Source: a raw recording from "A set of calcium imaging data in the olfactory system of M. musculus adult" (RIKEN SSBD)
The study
In vivo two-photon GCaMP imaging (Olympus FV1000) in the adult mouse olfactory system, covering sensory neurons, their axon terminals in glomeruli, and mitral/tufted (M/T) cells. The collection was made to compare activity during nasal airflow (natural breathing, artificial sniffing or continuous flow) and during odors at several dilutions.

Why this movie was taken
It is trial 3 at airflow rate 50 (probably mL/min) in field posterior4, one of several repeats there at rates 50 to 300. It shows M/T cell dendrites in glomeruli; the GCaMP variant is not recorded. Both panels show the same 509 x 509 µm field (1.99 µm per pixel). Left: fluorescence in gray, fixed contrast, gamma 0.8, lightly smoothed. Right: dF/F against the mean of 0-9 s, 4 µm blur: black no change, red +30%, yellow +80%, white +150% or more, blue -25%, cyan -50%. There are 104 frames, 0.429 s apart, from 0.0 to 44.2 s of a 45 s recording. Stimulus times are not recorded; onset near 13 s is only inferred from sampled trials, and the end is unknown. Limits: 3-frame running mean, no motion or bleaching correction, detector offset not subtracted, and too slow to resolve sniffs, so flicker or banding may be aliasing. No breathing trace is supplied.

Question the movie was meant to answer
Does M/T dendrite fluorescence in this field change during nasal airflow at this rate, and if so where, when and in which direction?

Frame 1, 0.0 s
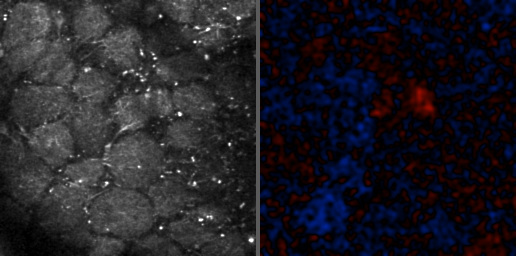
The dendrites of mitral and tufted (M/T) cells fill this patch of olfactory bulb, their GCaMP-labelled tufts packed into some two dozen rounded glomeruli roughly 60-130 µm across. Dark seams between the glomeruli probably hold unlabelled periglomerular cells, glia and vessels, and a few bright strands there look like dendrite shafts heading into tufts. The scattered bright puncta could be processes cut in cross-section or autofluorescent granules.

From other work, sensory neurons expressing the same receptor converge on one glomerulus and release glutamate onto its M/T tufts, while periglomerular interneurons inhibit both sides. Many sensory neurons also respond to air pressure, and airflow alone drives sensory axons in about half of glomeruli [PMC13116878], so flow without odor can excite some glomeruli and perhaps quiet others. The trial tests which ones here, since GCaMP reports the calcium that follows depolarization and spiking.

For now the tufts are near rest. Resting fluorescence is similar across the dense side but two- to fourfold dimmer in several glomeruli at the field's edges, through weaker labelling, lower resting calcium or depth. Two small neighbouring glomeruli near the field's centre sit above their own 0-9 s mean, the outer one by about 10%, while tissue beside the large lower glomerulus sits slightly below. This probably reflects ongoing, breathing-linked or spontaneous activity.

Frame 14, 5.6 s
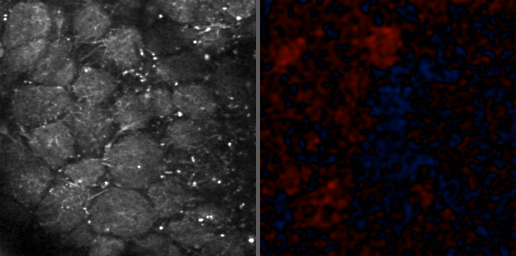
The M/T tufts are fluctuating on their own, more than 7 s before the inferred airflow onset, so this is the background any response must exceed. Glomeruli across the densely packed side of the field dip together at about 1-2.6 s, return to their mean near 4 s, and sit mildly above it by 5.6 s. The rise is clearest in a glomerulus at the field's edge, the one with dendrites fanning from its side, and the one beside the large lower glomerulus, at only about 5-10%. The other trials of this field do not repeat this pattern at the same time, as expected of unevoked activity.

The two small central glomeruli behave differently: their early excess is gone within a second, and the outer one falls below its mean at about 4-5 s. Glomeruli are therefore not simply rising and falling as one. Separate sensory drive or inhibition through periglomerular cells could explain this, but neither is shown.

Breathing probably contributes; sampled this slowly, its rhythm could alias into such a slow swing. The static puncta keep their position and contrast, so a focal shift is unlikely to explain it.

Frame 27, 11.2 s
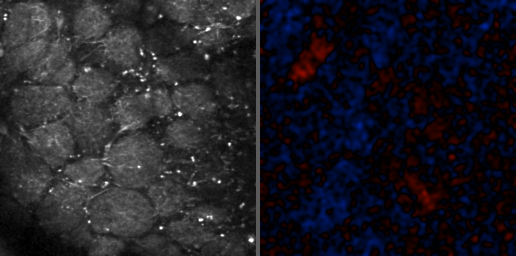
M/T tufts across the dense side of the field complete a slow, shared swing of calcium and settle slightly below their mean, still before the inferred airflow onset. The rise is staggered: the glomerulus with fanning dendrites is high at 5.6-6.4 s. The central tufts and the glomerulus beside the large lower one peak near 7.3 s, the latter at about 10%. Most have lost the excess by 9.4 s and sit 2-5% low by 10-11 s.

One elongated glomerulus, next to the corner pair, breaks from this pattern. It stands out at 8.6 s and stays about 8-10% above its mean through 11.2 s while its neighbours fall. Its persistence, confined to a band about 120 µm long, points to its own sensory drive or spontaneous bursting, since the static puncta show no matching shift.

The common swing probably reflects breathing, aliased here, or shared state-dependent input. Bleaching could deepen the late dip but would not explain the rise before it.

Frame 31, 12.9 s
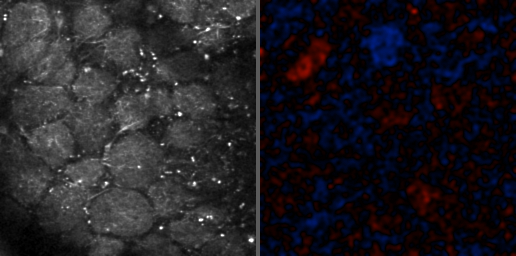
M/T tufts in individual glomeruli are now moving in opposite directions while the shared dip fades, with no field-wide response as the inferred airflow onset approaches. The glomerulus with fanning dendrites drops from 11.6 s and stays about 8-10% below its mean through 12.9 s. The decrease fills its outline, which suggests a shared loss of excitatory drive or inhibition. It was high at 5.6-6.4 s, however, and that raised its baseline, so part of the dip may simply be a return to rest.

The elongated glomerulus weakens to about 5% around 12.0 s, then recovers to roughly 10-15% above its mean by 12.9 s. Its tufts are therefore probably receiving renewed or fluctuating input rather than showing one slowly decaying transient. The large lower glomerulus's inner neighbour, on the side opposite the glomerulus that peaked at 7.3 s, stays about 5% raised, and most of the dense side returns near its mean.

Opposite changes in separate glomeruli, with steady puncta, argue against uniform bleaching or a focal shift. Because each frame averages three, the 12.9 s recovery could include the very start of airflow, though it begins too early to assign.

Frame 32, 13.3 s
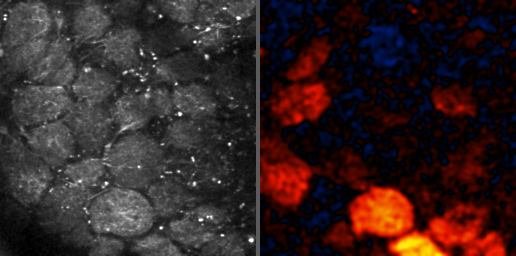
M/T tufts in a subset of glomeruli fire up together within one frame, at the inferred airflow onset, so this is probably the start of the airflow response. The large lower glomerulus jumps from near its mean to roughly 40-50% above it, and its neighbour at the field's edge reaches about 60%. Those beyond that neighbour rise about 20-30%, and one on the opposite edge, the broad one next to the elongated glomerulus and one on the sparse side at its level rise about 10-25%. Because of the three-frame averaging, the true step is probably steeper and larger.

The calcium rise fills whole glomeruli and stops at their borders, while the big glomerulus just above the large lower one barely changes. That patchwork fits shared input from each glomerulus's own sensory axons, perhaps pressure-sensitive or touched by trace odor, and argues against tissue movement. The same glomeruli light up at the same moment in three other trials at this rate, so a coincident deep sniff is an unlikely cause.

The glomerulus with fanning dendrites stays low, but its dip began earlier, so it cannot be credited to airflow-driven inhibition.

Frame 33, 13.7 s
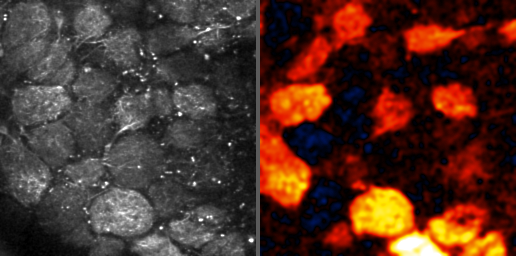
M/T tufts already responding climb steeply, and another set of glomeruli joins about 0.4 s after the first. The large lower glomerulus reaches roughly 85% above its mean and its edge neighbour about 130%. New responders, including a central glomerulus and two near the far edge, go from about zero to 25-40%, and the elongated glomerulus, already about 10% up, doubles or more to 25-30%. The far-edge glomeruli lag by one scan in every rate-50 trial, which a line-by-line scan would produce artificially. The central glomerulus, however, repeatedly lags two at its own level, so its drive probably builds more slowly. The three-frame mean stretches every rise.

In the central glomerulus the calcium rise tapers along the dendrite shaft leaving it, as expected if the M/T cells themselves are depolarizing.

The glomerulus between two strong responders slips about 3% below its mean, too little yet to separate from background. The glomerulus with fanning dendrites rises to about 8%, so its earlier dip was not sustained suppression by airflow.

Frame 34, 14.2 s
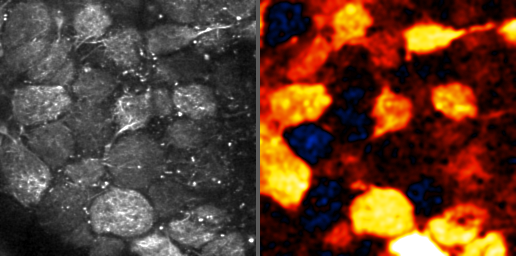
Excitation is still building across most M/T tufts, but the early and late responders are diverging in tempo. The large lower glomerulus gains only slightly, to roughly 100% above its mean. Since each value averages three scans, that small gain hides a true peak near 150% in its first scan, so its calcium is already falling. Its edge neighbour passes the map's 150% ceiling and reaches about 200% in the fluorescence itself. The later set climbs faster, to about 50-60% in the central glomerulus and 90% in one of the far-edge pair, which carries the rise out along its dendrite shaft, probably as M/T spiking spreads through the dendrite. The glomerulus with fanning dendrites follows, at about 20-25%, having dipped just before.

The elongated glomerulus, about 10% up before onset, has risen to roughly 35-40%. The step recurs in the other trials, so airflow probably drives its tufts too, on top of any ongoing activity.

Mild suppression begins alongside. The low glomerulus between two strong responders averages about -6%, deeper at its core, and the corner glomerulus sits only 2-4% low. Inhibition or reduced sensory drive could cause this.

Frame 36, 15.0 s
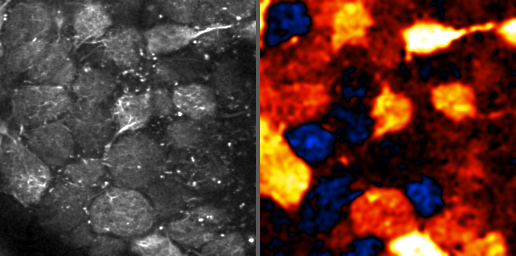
M/T responses now split into transient and sustained types. The large lower glomerulus falls from roughly 100% above its mean to about 35% in 0.9 s. The broad one beside the elongated glomerulus and the elongated one itself roughly halve, and those beyond the large one's edge neighbour also drop. That neighbour falls from its peak near 200% to about 150%, while the far-edge pair climbs, the nearer tuft to about 140%, along with the dendrite shaft. The central glomerulus peaks near 75% at 14.6 s and eases to about 60%. Since airflow could still be on, the early fall probably reflects receptor adaptation, recruited inhibition or a pause between sniffs.

In the large glomerulus, a spot where bright dendrites gather keeps about 70%, twice the rest, so its M/T branches may not all shut off together.

Suppression grows: the low glomerulus beside the large one dips to about -10% across its outline, as does the one between two strong responders, whose core reaches -20%, and another joins at the field's edge. Because these dips deepen as the large glomerulus fades, its current excitation alone cannot explain them. In odor studies, M/T calcium suppression nearly always came with reduced glutamate input [PMC8059884], so lost or presynaptically inhibited sensory drive is as likely as direct inhibition.

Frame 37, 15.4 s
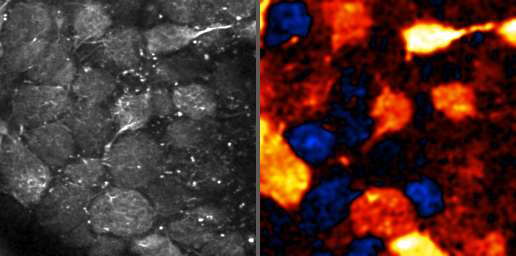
Decay of M/T calcium now spreads to glomeruli that had looked sustained. Tufts of the central glomerulus drop from about 60% to 40% above their mean, a late responder between the corner glomerulus and the far-edge pair falls by a similar amount, and the large glomerulus's edge neighbour slips from about 150% to 100%. The elongated glomerulus falls from about 20% almost to baseline, and the one on the opposite edge has been easing since 14.6 s, to about 65-75%. The far-edge pair declines least. Drive or inhibition therefore probably differs by glomerulus, since a common shut-off of airflow should bring all of them down, though slow calcium clearance could delay some.

In the central glomerulus, the dendrite shaft begins to gain calcium just as its tuft fades. The shaft also peaks 1.3 s or more after the tuft in other trials at this rate, so the lag is unlikely to be a chance tissue shift. Spikes spreading along the shaft or slower calcium handling there could explain it.

Suppressed glomeruli hold near -10%, so their dips are not relieved as neighbouring excitation wanes.

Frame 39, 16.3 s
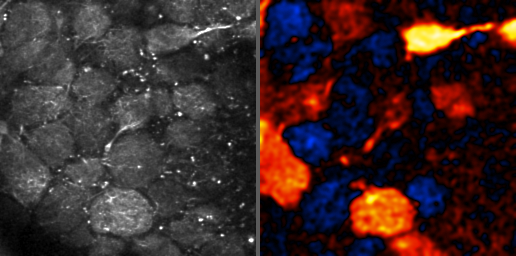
M/T tufts of the large lower glomerulus are re-excited while most other responders shut down, so its earlier fall was a dip rather than the end of its response. Its calcium climbs from about 30% to 50% above its mean and across its whole outline, which fits renewed sensory drive or release from inhibition. The dip and rebound recur at the same times in the other trials at this rate, so they belong to the airflow response rather than to a chance breath. Its edge neighbour, also among the first to respond, instead drops from roughly 100% to 30%, so a new sniff driving all early responders alike is unlikely.

The central tuft falls to about 10-15%, but its dendrite shaft rises to nearly 30%, through continued spiking or different calcium handling. The glomerulus on the opposite edge keeps decaying, and the far-edge pair begins to fade, its nearer tuft remaining near 100%.

The elongated glomerulus, excited at onset, now falls about 5-10% below its mean, and the corner glomerulus beside it sinks similarly, while the older dips roughly hold. Withdrawal of drive or lingering inhibition could explain both. The large glomerulus's rebound argues against simple global shut-off, but airflow's end remains unknown.

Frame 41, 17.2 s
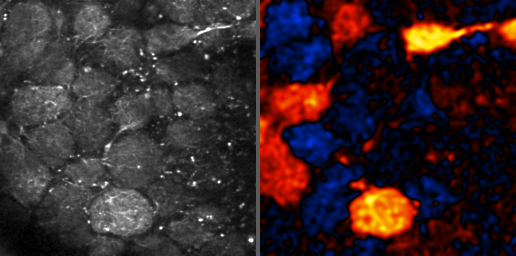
M/T tufts in a few glomeruli are re-excited while much of the airflow response keeps decaying. The large lower glomerulus gains only a little more, to roughly 55-60% above its mean. The glomerulus directly adjoining the opposite-edge one climbs steadily from about 20% to 30%, across its outline and into a short process at its corner. The one between the corner glomerulus and the far-edge pair also rises, to about 20-25%. Their different tempos suggest separately timed sensory drive or local release from inhibition; the opposite changes around them argue against a focal shift.

The opposite-edge glomerulus falls to roughly 25-30%, the large one's edge neighbour nearly reaches baseline, and the central tuft is spent. The central shaft still fades last, which favours slow calcium clearance.

Suppression now separates too: it eases in one glomerulus beside the large lower one but deepens to about -10% in the elongated glomerulus just inside the corner one, whose tufts were excited two seconds earlier. These dips therefore probably have local sources rather than one shared inhibitory signal.

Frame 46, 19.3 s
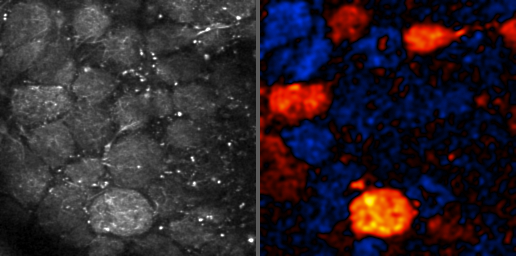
M/T tufts of the large lower glomerulus keep firing while most other responders wind down, leaving a sustained response in few glomeruli. The large one eases only slightly, to about 50% above its mean. After roughly 3 s near this level, slow calcium clearance alone is unlikely, so sensory drive or intrinsic bursting probably continues.

The adjoining glomerulus levels off near 20-25%, though the process at its corner fades. Its touching opposite-edge neighbour drops to about 10%, mostly after 18 s, so their M/T cells probably receive separate drive. The far-edge pair falls gradually, its nearer tuft from about 80% to 35%, with its shaft, as expected if spiking wanes and calcium is cleared. The central shaft finally reaches baseline by 18.0 s.

Suppression persists at about -10% in the glomerulus between these responders and in the corner glomerulus, and reaches about -15% in the elongated one, consistent with lasting inhibition or lost drive. A shallow dip of about 5% also spreads across mid-field tufts, including the central glomerulus that fired at onset. It recurs in the other trials and the static puncta barely dim, so it is probably an undershoot rather than bleaching.

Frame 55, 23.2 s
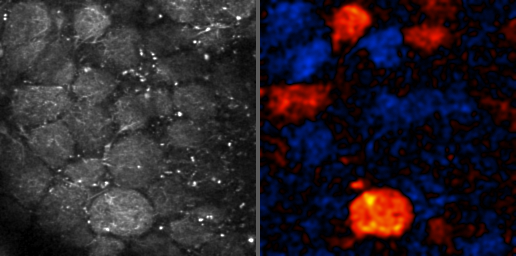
M/T tufts in the glomerulus between the corner one and the far-edge pair are re-excited about 8 s after inferred onset, while most other responders run down. Calcium there climbs gradually from about 15% to 25-30%, mostly after 21 s, which suggests renewed or slow sensory drive; the static puncta show no focal shift that would explain it.

Just beside it, the glomerulus with fanning dendrites becomes low across its whole outline by 21.5 s, at about -10 to -14%. Local inhibition or lost sensory drive would fit. The mid-field dip gathers into a distinct band at about -6 to -8% that includes the central glomerulus and one farther out at its level, both excited at onset. Uniform bleaching is therefore unlikely, and a post-excitatory undershoot is probable. The elongated glomerulus stays lowest, near -15%, also after early excitation.

The large lower glomerulus eases only to about 40%, so its input persists. The far-edge tuft and its shaft fade together to about 15% and near baseline. The adjoining glomerulus holds near 20% until 21.5 s, then drops to about 13-15%; its corner process brightened again from 20.6 s before fading, so its earlier fade was not final.

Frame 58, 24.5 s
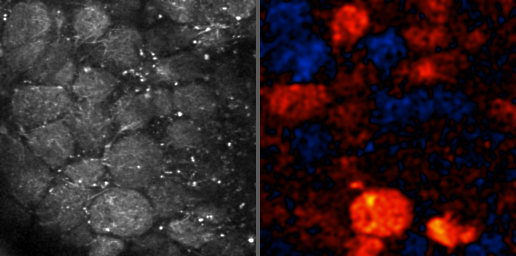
M/T tufts are re-excited in a few separate glomeruli about 10 s after the inferred airflow onset, beginning near 23.6 s. The strongest is an early responder near the field's edge, separated from the large lower one by the now quiet edge neighbour. Its calcium climbs from about 5% to 35% above its mean by 24.5 s. The rise is greatest on the side facing the large glomerulus, over 50% there, and ragged on the other, so its dendrites may be unevenly recruited. A small glomerulus touching the large one at the edge, silent at onset, follows to about 25%, and a fan of dendrites below the far-edge pair reaches about 20-25%.

The large glomerulus only eases, to about 35%, so a common new sniff acting equally on all is unlikely. The same late responders start near 23-24 s in the other trials at this rate, and at rate 300 a strongly sustained response collapses at 23-24 s. Airflow therefore probably ends about now, and this wave is probably an off-response, a rebound or a change of drive at its end.

A faint, shared rise also spreads over the dense side. The corner and elongated glomeruli and mid-field band stay low nonetheless, consistent with lasting local inhibition or lost drive.

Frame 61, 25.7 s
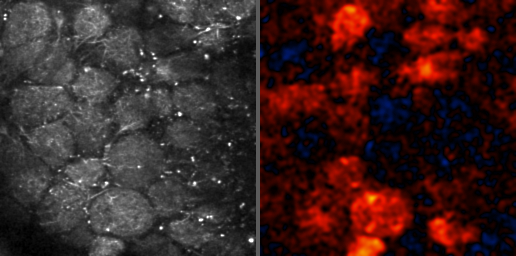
M/T calcium rises together across the dense side of the field while the suppressed glomeruli recover, so excitation and suppression seem to be resetting at once. The low corner tufts go from about -10% to slightly above their mean, mostly by 25.3 s, and the elongated glomerulus from about -10% to +2%. The dip between the corner and far-edge glomeruli shrinks, and the mid-field band persists mainly in the central glomerulus. The same recovery comes at nearly the same time in the other trials, so it is probably tied to the end of airflow rather than to another spontaneous swing. Waning inhibition or returning sensory drive would do this.

Larger, local gains sit on top. The small glomerulus touching the large one at the edge climbs from about 25% to 40-45%, and the dendrite fan below the far-edge pair reaches about 35%. The large glomerulus instead eases to about 25%, except where its bright dendrites gather, and the re-excited edge responder falls to about 25%. These opposite changes, with steady puncta, argue against a focal shift.

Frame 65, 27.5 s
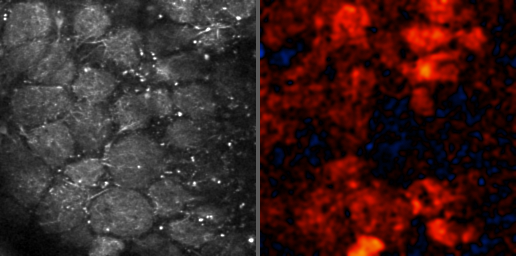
M/T activity appears to hand over between adjacent glomeruli: the large lower glomerulus finally winds down as a touching neighbour is recruited. The large one's tufts drop from about 25% to 13% above their mean, mostly by 26.6 s, and the spot of gathered dendrites fades too. Sensory drive is therefore probably ending about 13 s after inferred onset, with calcium clearance following.

Its neighbour climbs steadily from about 5% to 17%. The calcium rise forms a ring near 20%, leaving the core close to its mean, so tufts there may be unevenly driven. The ring recurs in several other trials, which makes a chance focal shift unlikely. At rate 300 the same neighbour rises after about 25 s although the large glomerulus has been silent since about 16 s, so release from that glomerulus's inhibition is not required; separate drive or recovery from its own suppression is more likely.

Suppression also lifts in the glomerulus with fanning dendrites and in the central one, which reach or approach their means by about 27 s. The small glomerulus touching the large one at the edge stays near 40%, so the wind-down is not global.

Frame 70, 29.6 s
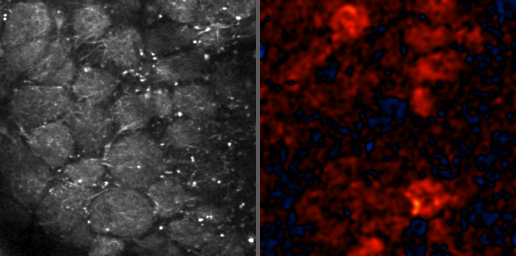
The second wave of M/T excitation is running down, leaving activity in a few glomeruli about 16 s after inferred onset. The dendrite fan below the far-edge pair falls from roughly 40% to 20% above its mean, mostly after 28.8 s. The far-edge tuft drops to about 12%, the small edge glomerulus to about 20%, and the re-excited edge responder to near 7%. The shared excess on the dense side fades too, so reduced common drive plus calcium clearance is likely.

The ring-like neighbour of the large glomerulus instead rises to about 20%, with rim foci near 45%, even as that glomerulus approaches baseline, which favours its own continuing drive. The elongated glomerulus also strengthens, to about 11%, having been among the lowest while others fired.

The outer small central glomerulus rises to 15-20% while the adjacent central tuft stays 2-3% low, consistent with separate inputs or local inhibition. The big glomerulus above the large one remains within a few percent of its mean, so it takes part in neither wave.

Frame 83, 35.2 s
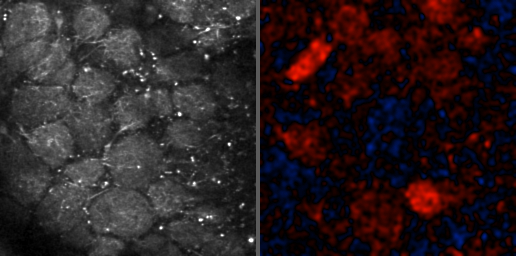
M/T activity has narrowed mainly to two separate glomeruli about 22 s after the inferred airflow onset. The elongated glomerulus climbs from about 11% to 18-22% above its mean by 31.3-32.6 s and then holds across its whole outline. This reverses a trajectory of excitation at onset and suppression afterwards. The same glomerulus rises late in every other trial examined in this field, whereas its small pre-airflow episode does not repeat well. Its late activity is therefore probably a slow rebound or delayed drive linked to the airflow, not only spontaneous bursting.

In the large lower glomerulus's neighbour, the calcium ring fills in by 31.3 s as its brightest rim spot fades, leaving the whole tuft near 20%. The uneven recruitment was therefore temporary, perhaps because drive or inhibition evened out across its dendrites.

Elsewhere the second wave keeps decaying. The small edge glomerulus nears baseline, and the outer small central one fades, flickers back to 10-15% at 32.6 s and is gone by 35.2 s. The large glomerulus keeps only about 6-8%.

The central tuft sits only about 3-5% low, and the big glomerulus above the large one is essentially unchanged, so neither shows clear renewed suppression.

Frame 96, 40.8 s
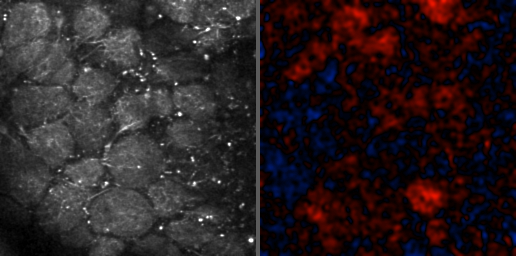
M/T tufts of the elongated glomerulus end their long active episode, about 27 s after the inferred airflow onset. Their calcium edges up to roughly 25% above its mean at 36.9 s, then falls to about 9% by 40.8 s across its whole outline. The late rise recurs in the other trials but usually outlasts this one. Airflow therefore probably sets up the episode, while fluctuating drive or bursting in this glomerulus decides when it stops. A small low patch at its flank stays low as it fades, so that dip does not simply follow this glomerulus's activity.

The large lower glomerulus's neighbour slips only to about 15-18%, probably still driven. The outer small central glomerulus flares to about 15% at 36.0 s, then more weakly near 39 s; these brief events could be short bursts or aliased breathing.

By 39.9 s the central tuft recovers to about +6%, and the fanning-dendrite glomerulus and others reach about 10%, while tissue at the dense side's edge stays slightly low. These changes are as small as the pre-airflow swing, so ongoing fluctuation could explain them, and bleaching alone cannot.

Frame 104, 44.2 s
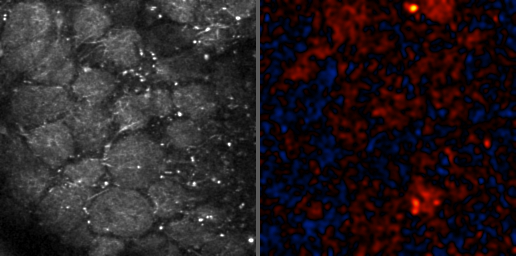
M/T tufts in the large lower glomerulus's neighbour rise once more and then fade unevenly as the recording ends. Their calcium climbs from about 15% to 20-22% above its mean by 42.1-42.9 s. By 44.2 s most of the tuft is near 14%, but rim foci remain, the stronger at roughly 35% or more. A few dendrites may still be driven or clearing calcium slowly; a slight focal shift could also contribute.

The central tuft swings about 2% below its mean at 42.1-42.9 s and returns to about +6% by 44.2 s, probably part of ongoing fluctuation. The fanning-dendrite glomerulus eases to about 3%. A punctum near the far-edge pair brightens abruptly, more likely through tissue movement than M/T firing.

Overall, this trial supports glomerulus-specific excitation beginning near 13.3 s, weaker local suppression, and a second wave near 24 s. Three other trials at the same rate repeat this sequence in the same glomeruli, so it is very probably driven by airflow and its end, although the stimulus times themselves are not recorded.

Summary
Olfactory sensory neurons excite mitral/tufted (M/T) tufts within glomeruli, while periglomerular cells can inhibit either side. GCaMP reports the resulting dendritic calcium.

From 0 to 12.9 s, M/T tufts fluctuated by about 5-10% without the inferred airflow. At 13.3 s several glomeruli rose within one frame, and others joined by 13.7-14.2 s, including the elongated glomerulus at 35-40%. The large lower glomerulus reached about 100% above its mean and its edge neighbour about 200%, beyond the map's 150% ceiling. A few nearby glomeruli fell to only about -10%, with cores near -20%.

Tempos then diverged. Many responders faded by 16-17 s, the far-edge pair outlasted them, and the large glomerulus dipped at 15.0 s, rebounded to 55-60% by 17.2 s and wound down near 26-27 s. Some early responders, the elongated one most, sank below their means. From 23.6 s a partly different set rose as suppression lifted. After 30 s activity narrowed mainly to the elongated glomerulus and the large one's neighbour, each near 20%. Local drive, adaptation, inhibition and ongoing fluctuation probably combine to produce this.

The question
Yes, with timing inferred. M/T dendrite fluorescence changes sharply at 13.3 s, mainly upward. The 13.3-14.2 s frames show whole glomeruli rising, led by the large lower glomerulus and its edge neighbour; 15.0 and 17.2 s show neighbours falling below their means. Three other trials at this rate repeat the same map (spatial correlation 0.97-0.99 at 13.7-14.6 s), whereas the fluctuations at 4-6.5 and 10-12.4 s match poorly. The 23-29 s wave also repeats, starting near 23.6 s. At rate 300 a sustained response collapses at 23-24 s, so airflow probably lasts about 10 s and the wave is probably an off-response or rebound. The late elongated-glomerulus activity recurs too, though its duration varies. Stimulus and breathing times are still missing, and no zero-flow trial was available.

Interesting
1. The large glomerulus dipped and rebounded while its edge neighbour, also an early responder, collapsed. The dip and rebound recur in every trial at this rate, so I am confident in them but not their cause: input with different adaptation, or different inhibition. Imaging sensory terminals and M/T tufts together, with faster scanning and a breathing trace, would separate these.

2. Suppression lasted about 8 s and lifted near 24 s. At rate 300 the large one's neighbour was suppressed although the large glomerulus was nearly silent after about 16 s, so that glomerulus's continuing activity is not the sole cause. In odor studies M/T calcium suppression nearly always came with reduced glutamate input [PMC8059884], which favours lost or presynaptically inhibited sensory drive over direct inhibition of the tufts. Imaging glutamate and calcium together, with local GABA-A and GABA-B receptor block, would test this.

3. As glomeruli took over after 24 s, calcium in the large one's neighbour began as a ring and filled in by 31.3 s. The core also lagged the rim in the other trials at this rate, so a chance focal shift is unlikely. Sister M/T cells of one glomerulus can respond differently [PMC5890244], so its dendrites may be recruited unevenly. Confidence is moderate. Sparse labelling and volume imaging would test this.

